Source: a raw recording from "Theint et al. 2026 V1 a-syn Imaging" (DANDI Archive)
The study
Lewy body dementias involve alpha-synuclein aggregates in cortical neurons and impaired visual perception. The authors inject primary visual cortex (V1) of Thy1-jRGECO1a mice with alpha-synuclein pre-formed fibrils, which seed aggregates, or a control solution, and image the awake mice through a cranial window over the following months.

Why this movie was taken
It is one of many recordings collected to compare spontaneous and visually evoked activity; it was not chosen for what it shows and may be uneventful. Male mouse 123, awake and head-fixed before a black screen, 7 months after injection; fibrils or control is not stated. Upper layers of V1, 111 µm deep. jRGECO1a brightens in neurons and their processes when they fire; it does not report aggregates. Left: fluorescence at fixed contrast. Right: same field, dF/F over each pixel's 30th percentile in this clip, 0% black to +66% white; faint flickering grain is photon noise. Raw 10 Hz frames 1084-1683 of 3000, averaged in fours (0.4 s per frame, 59.6 s), rigidly aligned and smoothed; depth motion and bleaching are uncorrected. Pixels 1.1 µm. No stimulus.

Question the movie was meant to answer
What spontaneous calcium activity, if any, occurs in this field, where and when?

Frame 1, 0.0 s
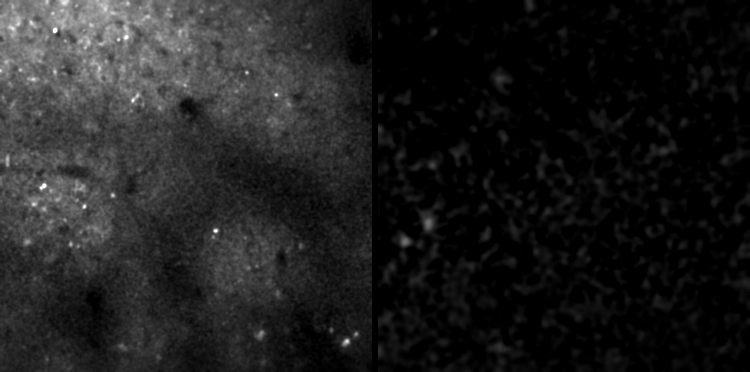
The tissue is the upper cortex of V1 in an awake mouse, where pyramidal cell bodies, dendrites and axons are packed into a dense neuropil threaded by blood vessels. When a neuron fires, calcium enters through voltage-gated channels and binds jRGECO1a, which brightens within tens of milliseconds. In Thy1-jRGECO1a lines somatic signals halve in roughly 110 to 180 ms as calcium is pumped out [PMC6181368], so most of a transient can clear within one 0.4 s frame. With the screen black and no stimulus, any activity would come from recurrent cortical circuits, thalamic input and arousal or movement. The recording asks how often these neurons fire on their own. It cannot show alpha-synuclein itself, and this mouse's treatment is unknown.

At this moment most of the network is quiet: dF/F is little more than photon grain across the field. Two neighbouring spots, roughly soma-sized, stand out at perhaps a third above baseline beside a patch of brighter, punctate neuropil, so probably two neurons or thick dendrites are active; one frame cannot tell whether their calcium is rising or falling. The compact bright puncta in the fluorescence are mostly silent in dF/F, so they are probably stored indicator, which jRGECO1a is known to form in lysosomes [PMC4846379], rather than firing cells. The dark bands and gaps are probably vessels absorbing light.

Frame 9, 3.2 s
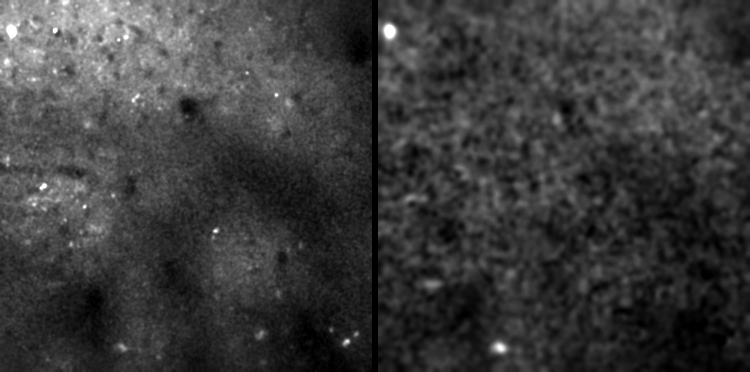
The network moves from scattered single-cell firing to broader activity. The two spots active at the start are gone within 0.4 s, so they were probably brief or already decaying transients. At 0.8 s a lower-edge neuron and a spot at the side edge brighten clearly; the side spot lasts to 1.2 s, and by 2.0 s the tissue is nearly silent.

Two neighbouring cells near the side edge then light up. One peaks at 2.8 s and is gone by 3.2 s, while the other climbs past two thirds above baseline, probably a burst of spikes whose calcium adds up faster than it is pumped out. The lower-edge neuron also saturates at 3.2 s, its second bout after 0.8 s.

The neuropil rises with them, from about 7% below baseline at 2.4 s to 16% above at 3.2 s, unevenly across the field. Shared synaptic input, perhaps from an arousal change, would raise calcium in many dendrites and axons together. The lysosome-like puncta keep their contrast while the neuropil around them brightens, so neither a depth shift nor brighter illumination explains the rise well.

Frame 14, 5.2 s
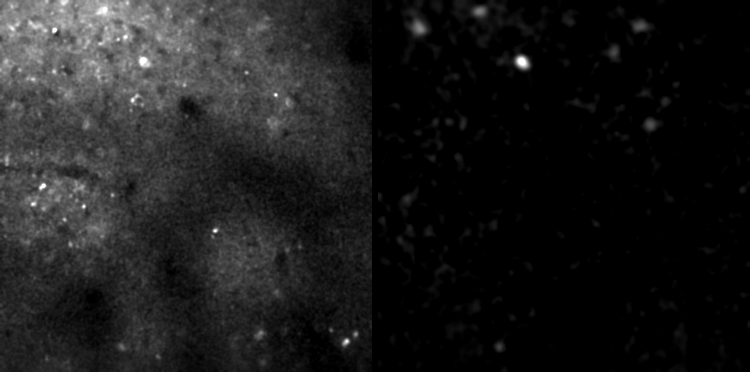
Firing passes from one small set of neurons to another while the neuropil stays strongly active and then quiets. The side-edge cell that saturated at 3.2 s dims stepwise over about 0.8 s, and a cell near the upper edge flashes only around 4.0 s. An upper-field cell jumps past two thirds above baseline between 4.0 and 4.4 s and stays bright to 5.2 s, probably a burst whose spikes keep replenishing calcium. One cell on the far side peaks at 4.4 s and then fades, while the lower-edge neuron dims by 4.0 s, brightens again at 4.4 to 4.8 s and dims, consistent with two bouts of spiking.

The neuropil holds 14 to 17% above baseline through 4.4 s, eases to 9% at 4.8 s and is 6% below at 5.2 s, leaving the bursting cell and a few weaker spots. Fast indicator lines clear most of their signal in 0.4 s, so a widespread loss of synaptic input can account for much of this steep fall. The stored-indicator puncta do not change contrast across the step, which argues against a depth shift or a brightness change.

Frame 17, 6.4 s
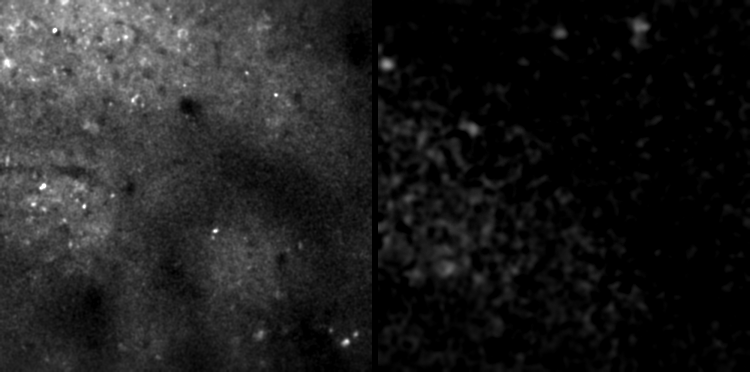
The bursting neuron stops, and a different small set of cells takes over. Its signal falls from beyond two thirds above baseline to a residue of about a quarter by 5.6 s, then lower at 6.0 s, as the weaker spots around it also vanish. Pumps and buffers clearing calcium once spiking ends can produce this course.

The side-edge cell that flashed at 2.4 to 2.8 s switches on again by 5.6 s and holds through 6.4 s, probably sustained by repeated spikes. The rest is nearly silent at 6.0 s. By 6.4 s one upper-edge cell active at 5.2 s is bright again, consistent with a second bout, and two soma-sized spots brighten within or beside a patch of rising neuropil.

That rise is confined to one side of the field, about 5% above baseline there against 3% below on the far upper side. Local dendritic and axonal input is the best explanation, because the puncta show no loss of focus.

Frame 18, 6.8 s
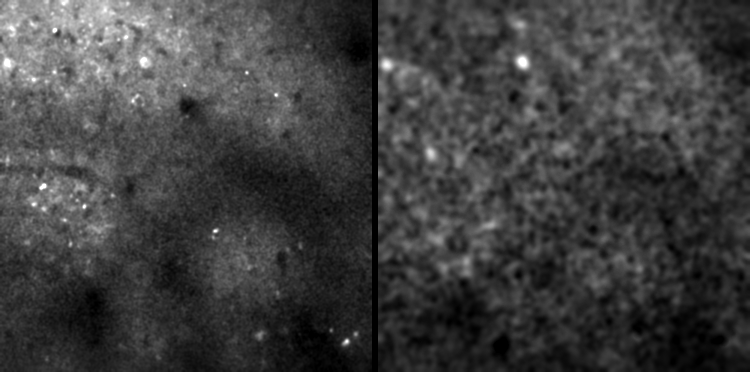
The whole network now seems to join in: neuropil calcium rises across the field within 0.4 s, from about 2% below baseline to 17% above, including the side that was silent at 6.4 s. jRGECO1a rises fast enough for this to be a synchronous volley of input, perhaps with a change in arousal, driving many dendrites and axons together. In mouse V1, stimulus-independent neuropil fluctuations are known to be coherent over at least 200 µm [PMC5519560]. The stored-indicator puncta keep the same contrast through this step, so brighter illumination or a depth shift is a poor explanation. The one-sided rise at 6.4 s now looks more like the start of this wider event than purely local input.

One neuron stands out from that background: the upper-field cell that burst at 4.4 to 5.2 s had almost faded and now exceeds two thirds above baseline again, a compact soma also bright in raw fluorescence, probably firing a second burst. The side-edge cell stays active and a smaller spot brightens, while the two upper-edge cells are no longer distinct, so the active set has changed again.

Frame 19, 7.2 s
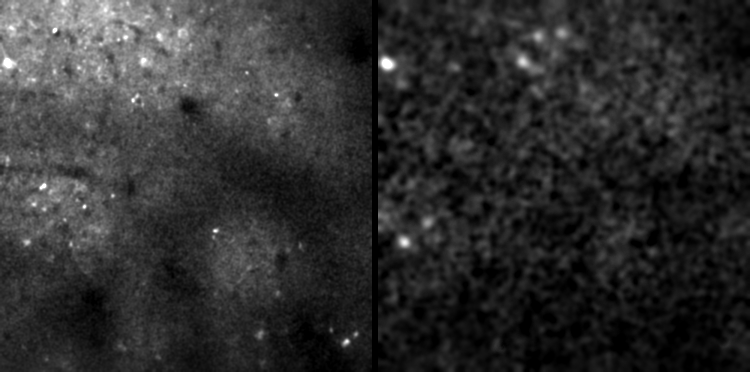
The network drops back from a field-wide rise toward sparse firing: neuropil calcium falls from 17% to about 8% above baseline within 0.4 s, while a few cells stay active or switch on. The side-edge neuron, active since 5.6 s, climbs beyond two thirds above baseline as its surroundings dim, so it is probably still spiking and adding calcium faster than pumps clear it. The soma that flared at 6.8 s has partly faded, as expected once a burst slows or ends, and the smaller spot below it is gone.

Two soma-sized spots appear near the upper edge. The two beside the cluster of bright puncta also light up together, in the same places as at 0.0 s, the stronger one now newly visible in raw fluorescence. Their joint return suggests shared input or two parts of one neuron.

Losing about half of the neuropil signal in 0.4 s is well within jRGECO1a clearance in these mouse lines, and the puncta show no focus change. A brief synchronous volley therefore remains the best reading of 6.8 s.

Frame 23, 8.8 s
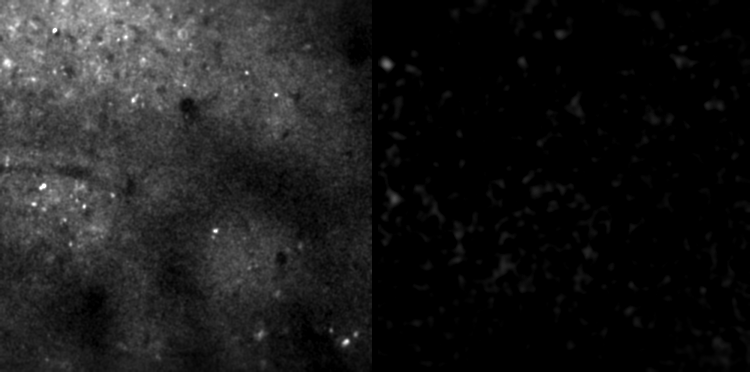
The side-edge neuron ends its long bout: it stays beyond two thirds above baseline through 8.0 s, then dims stepwise to a weaker signal at 8.8 s. That slope over about a second fits spiking that slows or stops while pumps clear calcium. Firing meanwhile passes to other cells. A deeper-field soma emerges at 7.6 s and is bright by 8.0 to 8.4 s, and two neighbouring somata in the middle of the field build up from 8.0 to 8.4 s. The two spots beside the puncta fade together by 7.6 s, as brief transients would.

At 8.8 s almost everything falls together: the neuropil goes from about 6% above baseline to 5% below in 0.4 s, so even the photon grain darkens. The baseline is each place's usual quiet level in this clip, not zero calcium, so a real lull in shared input can take the tissue below it. The stored-indicator puncta keep their contrast, and the fall is within the indicator's clearance. This is probably a network-wide quiet moment rather than a depth shift.

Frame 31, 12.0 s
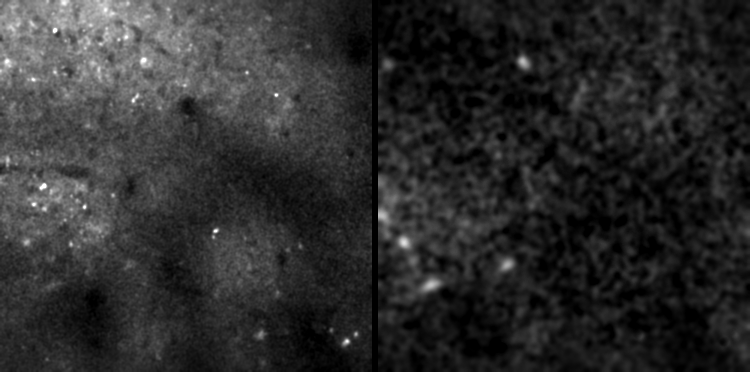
The network passes through its quietest stretch and then a new small set of neurons fires. Neuropil calcium bottoms out at about 10% below baseline at 9.2 s. At 10.0 s the half nearest the puncta cluster has recovered to a few percent above baseline while the far upper half stays about 9% below, with a diagonal boundary between them. The puncta hold their contrast and the image stays aligned, so this looks like input returning to one part of the cortical sheet first, rather than tilted tissue. By 10.8 s activity is back across the field.

The stronger spot beside the puncta is weakly active from 10.8 s and a deeper-field soma at 11.2 s. At 11.6 s three cells start faintly: the upper-field neuron that burst at 4.4 and 6.8 s, one at the side edge and an elongated one below the bright puncta, perhaps a thick dendrite. By 12.0 s they and the two earlier cells stand out together, with the upper cell also clear in raw fluorescence. The stepwise start favours summed spike-driven calcium. Nearby neuropil rises too, strongest on the puncta side, consistent with shared local input.

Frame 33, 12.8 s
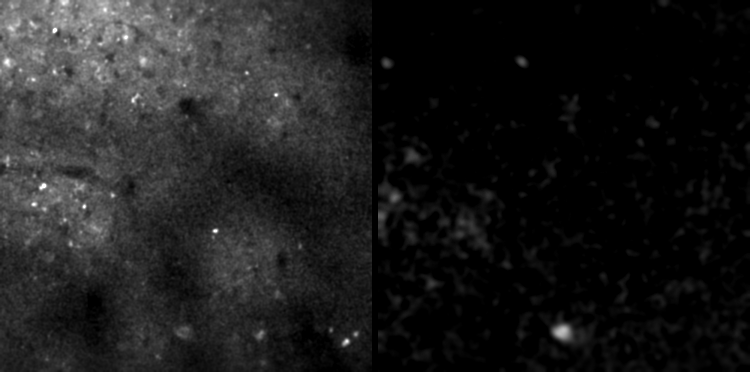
Firing shifts to one neuron near the lower edge as the group active at 12.0 s fades. This soma, about 70 µm from the lower-edge cell active at 3 to 5 s, was undetectable at 12.0 s, appears by 12.4 s and is brighter still at 12.8 s, when it also stands out as a rounded cell body in raw fluorescence. Its rise begins before the neuropil quiets and continues through it, so it is probably a burst adding calcium faster than pumps clear it.

The earlier cells do not fade together: one compact cell beside the puncta is gone by 12.4 s, while the upper and elongated ones dim in steps. Several spots at the side edge and one near the upper corner brighten at 12.4 s, then weaken. These staggered courses suggest separate spiking.

At 12.8 s the neuropil falls from about 8% above baseline to 4% below. That is within jRGECO1a clearance, and the puncta do not change contrast, so shared input has probably dropped out rather than the tissue moving.

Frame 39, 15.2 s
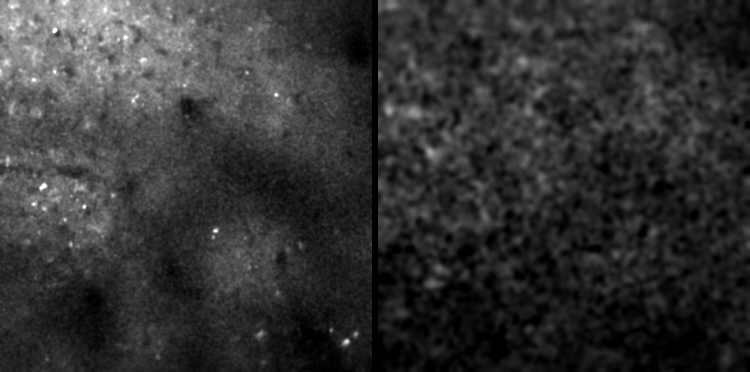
The lower-edge neuron finishes its bout, and the remaining firing is weak and scattered. Its calcium dips at 13.2 s, peaks beyond two thirds above baseline at 13.6 s, falls to a remnant at 14.0 s and is nearly gone by 14.4 s, probably renewed spiking followed by clearance. It rises and falls alone while the tissue changes little, as single-cell firing should.

Near the upper edge, a few small spots brighten faintly together at 13.6 s. One of them, the upper neuron active since 11.6 s, nearly vanishes at 14.0 s, flashes at 14.4 s and fades by 14.8 s, consistent with a short separate burst. The side-edge and elongated cells are weakly active at 14.0 s.

At 15.2 s neuropil rises from about 2% below baseline to 10% above, strongest in its upper part, with only modest spots at the side edge. Synchronous input is the best explanation, because the puncta keep nearly the same contrast as the neuropil around them brightens.

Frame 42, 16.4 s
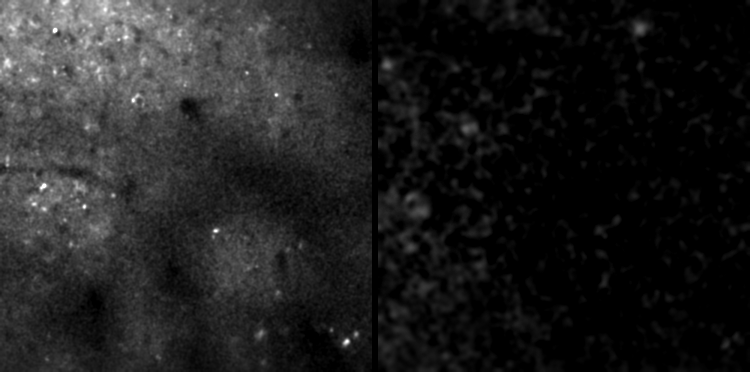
One neuron near the side edge fires a strong, brief burst, then a weaker set of cells takes over. This soma was one of the modest spots at 15.2 s. By 15.6 s it exceeds two thirds above baseline and stands out in raw fluorescence as a rounded cell body with a darker centre, as expected when indicator fills the cytoplasm but not the nucleus. The neuropil does not rise with it, so spike-driven calcium is the clear explanation. It falls to a remnant at 16.0 s and is gone by 16.4 s, a fast decay that fits the end of a short burst.

A mid-field patch, diffuse at 16.0 s, becomes a compact soma at 16.4 s as an upper-edge cell appears. Both are probably weakly active. The neuropil meanwhile drops about 2% below baseline away from the side edge, which stays slightly above. With the puncta contrast unchanged, this is probably input fading from most of the field first.

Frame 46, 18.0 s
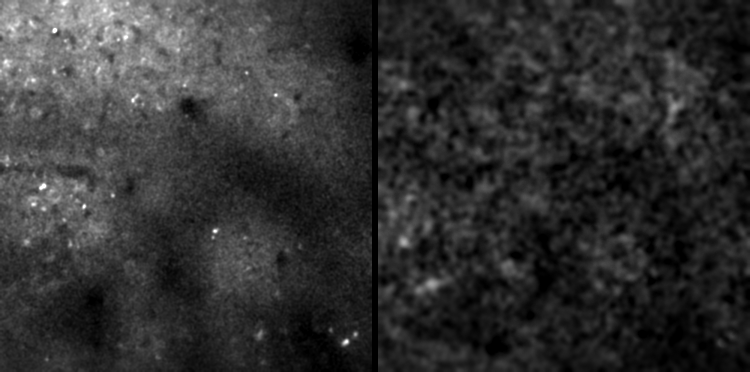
The network passes through another lull, in which only a few short-lived neuronal events stand out. The two cells that appeared at 16.4 s fade by 16.8 s. Neuropil calcium drops first on the far side, about 7% below baseline at 16.8 s while the puncta side is still slightly above, and by 17.2 s almost all of it is low. The puncta keep their contrast throughout, so this is probably shared input ebbing across the field, not tissue motion.

Two small spots still rise above the dark background at 17.2 s, one of them next to the puncta cluster. At 17.6 s the clearest event follows: the side-edge soma that burst at 15.6 s brightens strongly again and shows in raw fluorescence, then weakens at 18.0 s. A second brief burst from the same cell is likely.

By 18.0 s neuropil has risen to about 10% above baseline across the field, with few distinct cells; the spot by the puncta reappears. A shared volley driving dendrites and axons, with little synchronous somatic firing at this depth, would look like this.

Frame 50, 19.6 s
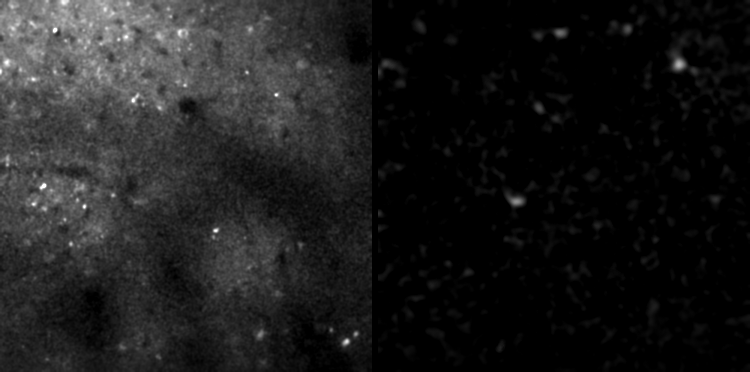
Firing now passes through several small groups of neurons in sequence. The side-edge neuron of the long bout at 5.6 to 8.8 s, not distinct at 18.0 s, exceeds two thirds above baseline by 18.4 s and shows in raw fluorescence. It then dims over about 1.2 s, a fast rise and slower fall that suggest spiking tapering off while pumps clear the calcium. The neuropil does not jump with it. A neighbouring cell below it peaks one step later, at 18.8 s, while the two spots beside the puncta cluster, lit together again at 18.4 s, have already faded.

A pair near the upper edge appears at 18.8 s and another upper cell peaks at 19.2 s, when a mid-field soma also switches on. That soma tapers on one side, perhaps into a dendrite. These staggered onsets suggest loosely coordinated spiking rather than one volley.

At 19.6 s the neuropil falls from about 6% above baseline to 4% below, within the indicator's clearance and without a change in the puncta. The upper and mid-field cells remain visible above it, so their calcium outlasts the shared input.

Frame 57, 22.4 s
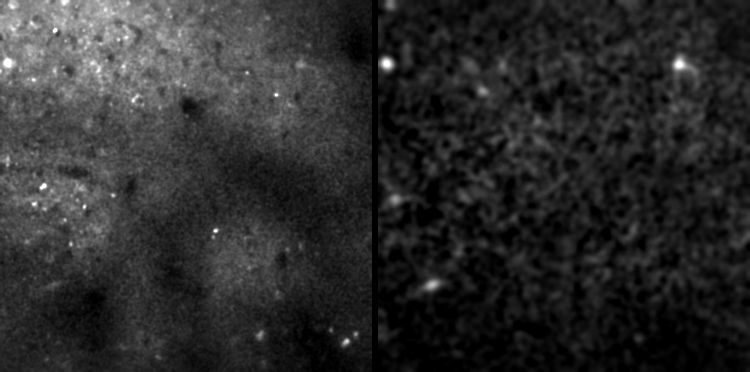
One neuron at the side edge keeps firing while the network around it is quiet and then recovers. The soma is bright by 20.8 s in a field otherwise below baseline, weaker at 21.6 s, then beyond two thirds above baseline at 22.0 s and prominent in raw fluorescence. That fits two bouts of spiking, the second adding calcium before the first had fully cleared. It begins to shrink back at 22.4 s just as neuropil rises, so it is firing independently of the shared signal.

The upper cell from 19.6 s was lost by 20.4 s. It returns faintly at 22.0 s and strongly at 22.4 s, with a curved process that is probably a calcium-filled dendrite. The elongated cell below the puncta appears briefly at 20.4 s and again from 22.0 s, so both probably resume firing.

Neuropil falls about 7% below baseline at 20.4 s, recovers at 21.2 s mainly in the lower field, dips again at 21.6 s and rises everywhere by 22.4 s. The puncta stay in focus, so these are probably waves of shared input reaching different parts of the field unequally.

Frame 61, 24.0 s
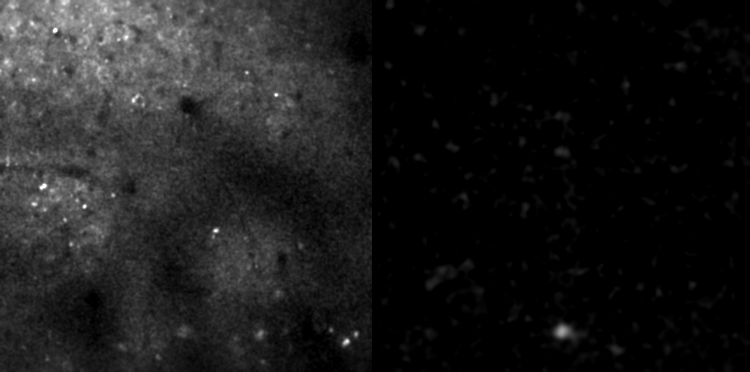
Firing passes from the side-edge, upper and elongated cells to two other neurons before the network quiets again. The upper cell and its process dim sharply by 22.8 s while the side-edge soma stays bright. That soma then dims over the next steps, consistent with calcium clearance after its long bout. Neuropil changes little at first, so these separate declines probably reflect individual cells ceasing to spike.

A mid-field soma appears at 23.2 s, roughly triangular as a pyramidal neuron might be, and holds at 23.6 s. The lower-edge soma that burst at 12.4 to 14.0 s, barely detectable at 23.2 s, brightens strongly by 23.6 s and shows in raw fluorescence. Because the surrounding neuropil is dimming slightly rather than rising, a burst is the best explanation.

At 24.0 s the neuropil drops from about 4% above baseline to 5% below while the puncta keep their contrast, so this is probably another loss of shared input. The lower-edge soma remains bright, and the mid-field cell's abrupt fading probably marks the end of its firing.

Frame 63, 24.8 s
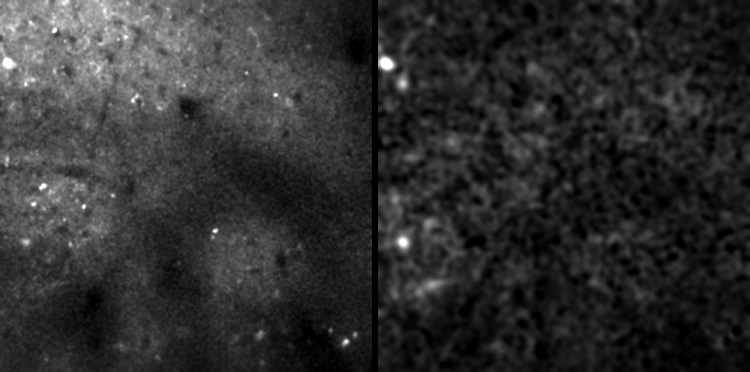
Firing moves from the lower-edge neuron to a small group along the side edge as shared activity returns. The recurrent side-edge neuron reappears at 24.4 s, while much of the tissue is still below baseline. By 24.8 s it exceeds two thirds above baseline and is a bright cell body in raw fluorescence, far outpacing the neuropil, so a burst is likely. A smaller cell beside it emerges only at 24.8 s. The stronger spot next to the puncta cluster builds over the same two steps, consistent with summed spike calcium, with its partner weakly visible, and the elongated cell below is active again.

Neuropil recovers in two steps, from 5% below baseline at 24.0 s to 8% above at 24.8 s. The puncta keep their contrast, so shared synaptic input is the likely source.

The lower-edge soma falls to a faint residue by 24.4 s. A drop this steep is expected once a burst ends, given how quickly the indicator clears in these mice.

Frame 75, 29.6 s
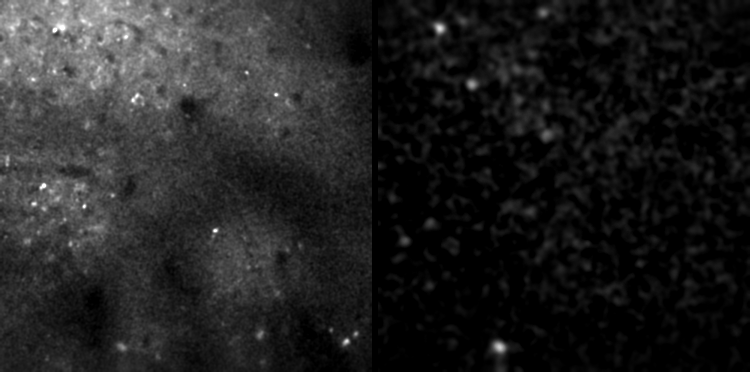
One neuron near the lower edge stays active for more than four seconds while the cells above it fire briefly and in turn. It is the cell that fired at 0.8 and 3 to 5 s and then stayed mostly quiet. Its soma is bright by 25.2 s and remains so to 29.6 s, when it dims a little. Most surrounding neuropil stays within a few percent of baseline, so repeated spiking replenishing calcium is the best explanation.

The saturated side-edge soma fades by 26.4 s, returns weaker at 27.2 to 28.0 s and is gone by 28.8 s, probably two bouts. Different upper cells appear at 25.6, 27.2 and 27.6 to 28.0 s. At 28.8 s a loose group joins in: in one cell by the upper puncta the cytoplasm brightens around a dark nucleus, then is quiet by 29.6 s, while two others brighten further, suggesting separate spiking.

At 26.8 s a three-armed signal starts faintly on the side edge, peaks at 27.2 s and is gone by 27.6 s. Its side arm lies about 13 µm from the nearby vessel, which does not change, so it is probably a branching dendrite carrying a brief calcium event.

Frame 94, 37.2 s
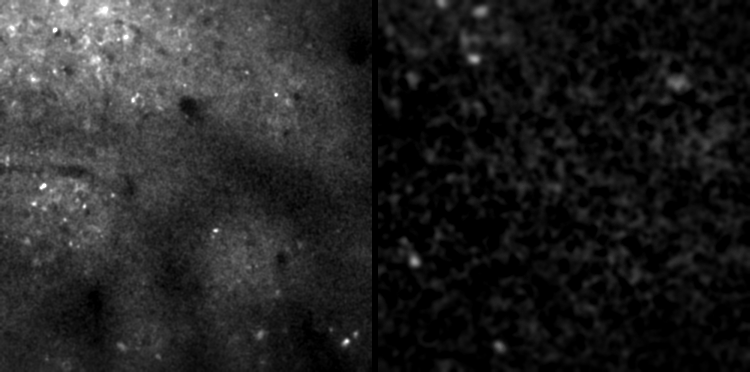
The lower-edge neuron continues its long bout, with only short gaps; the slight dimming at 29.6 s was not the end. The soma is beyond two thirds above baseline at 30.8, 32.0 and 33.6 to 34.0 s, drops out near 33.2 s, and is weaker at 34.8 s while the surrounding neuropil changes by only a few percent. It is bright again at 36.4 to 36.8 s and faint at 37.2 s. Repeated spiking with partial calcium clearance between bouts is the best explanation.

Other neurons take shorter turns. The two spots beside the puncta cluster stand out together at 30.8 s. By 32.0 s they are gone, neuropil has risen and several upper cells are active; the brightest, a tapered cell at the far side, also shows in raw fluorescence. Shared input could recruit them, and the puncta give no sign of a matching focus change.

Two side-edge cells fire at 33.6 s, then activity above thins. An upper soma appears at 35.6 s and persists to 37.2 s, a far-side cell peaks at 36.4 s and weakens, and one below the puncta builds from 36.0 s, probably renewed scattered spiking.

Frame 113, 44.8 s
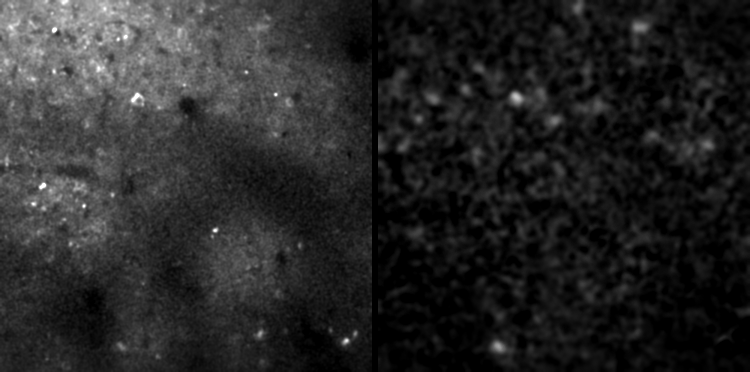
The lower-edge neuron resumes firing after a pause around 38.0 s. It brightens by 38.4 s, stays active and saturates at 40.0 to 40.8 s and 41.6 to 42.4 s, fitting repeated spiking with partial calcium clearance between bouts. Neuropil beside it also rises, to about 12% above baseline at 40.0 s and 15% at 42.4 s, while the far upper tissue stays near 2 to 4%. With no focus change in the puncta, this is probably local dendritic and axonal input around the active cell.

Upper-field cells take shorter, staggered turns. A neighbouring pair lights up strongly at 42.4 s; one member had appeared alone at 38.0 to 38.4 s, which argues for separate spiking. The brighter member sits on a puncta group that surrounds a dark, nucleus-sized centre. At 42.4 s the cytoplasm between those puncta fills in, completing the ring, and it fades in steps to 43.6 s. It is therefore probably a firing soma that carries stored indicator around its nucleus.

Neuropil calcium falls to about 4% below baseline at 44.0 s, a mild lull. By 44.8 s the lower-edge cell and the ring-shaped cell are active again, with weaker cells on the far side.

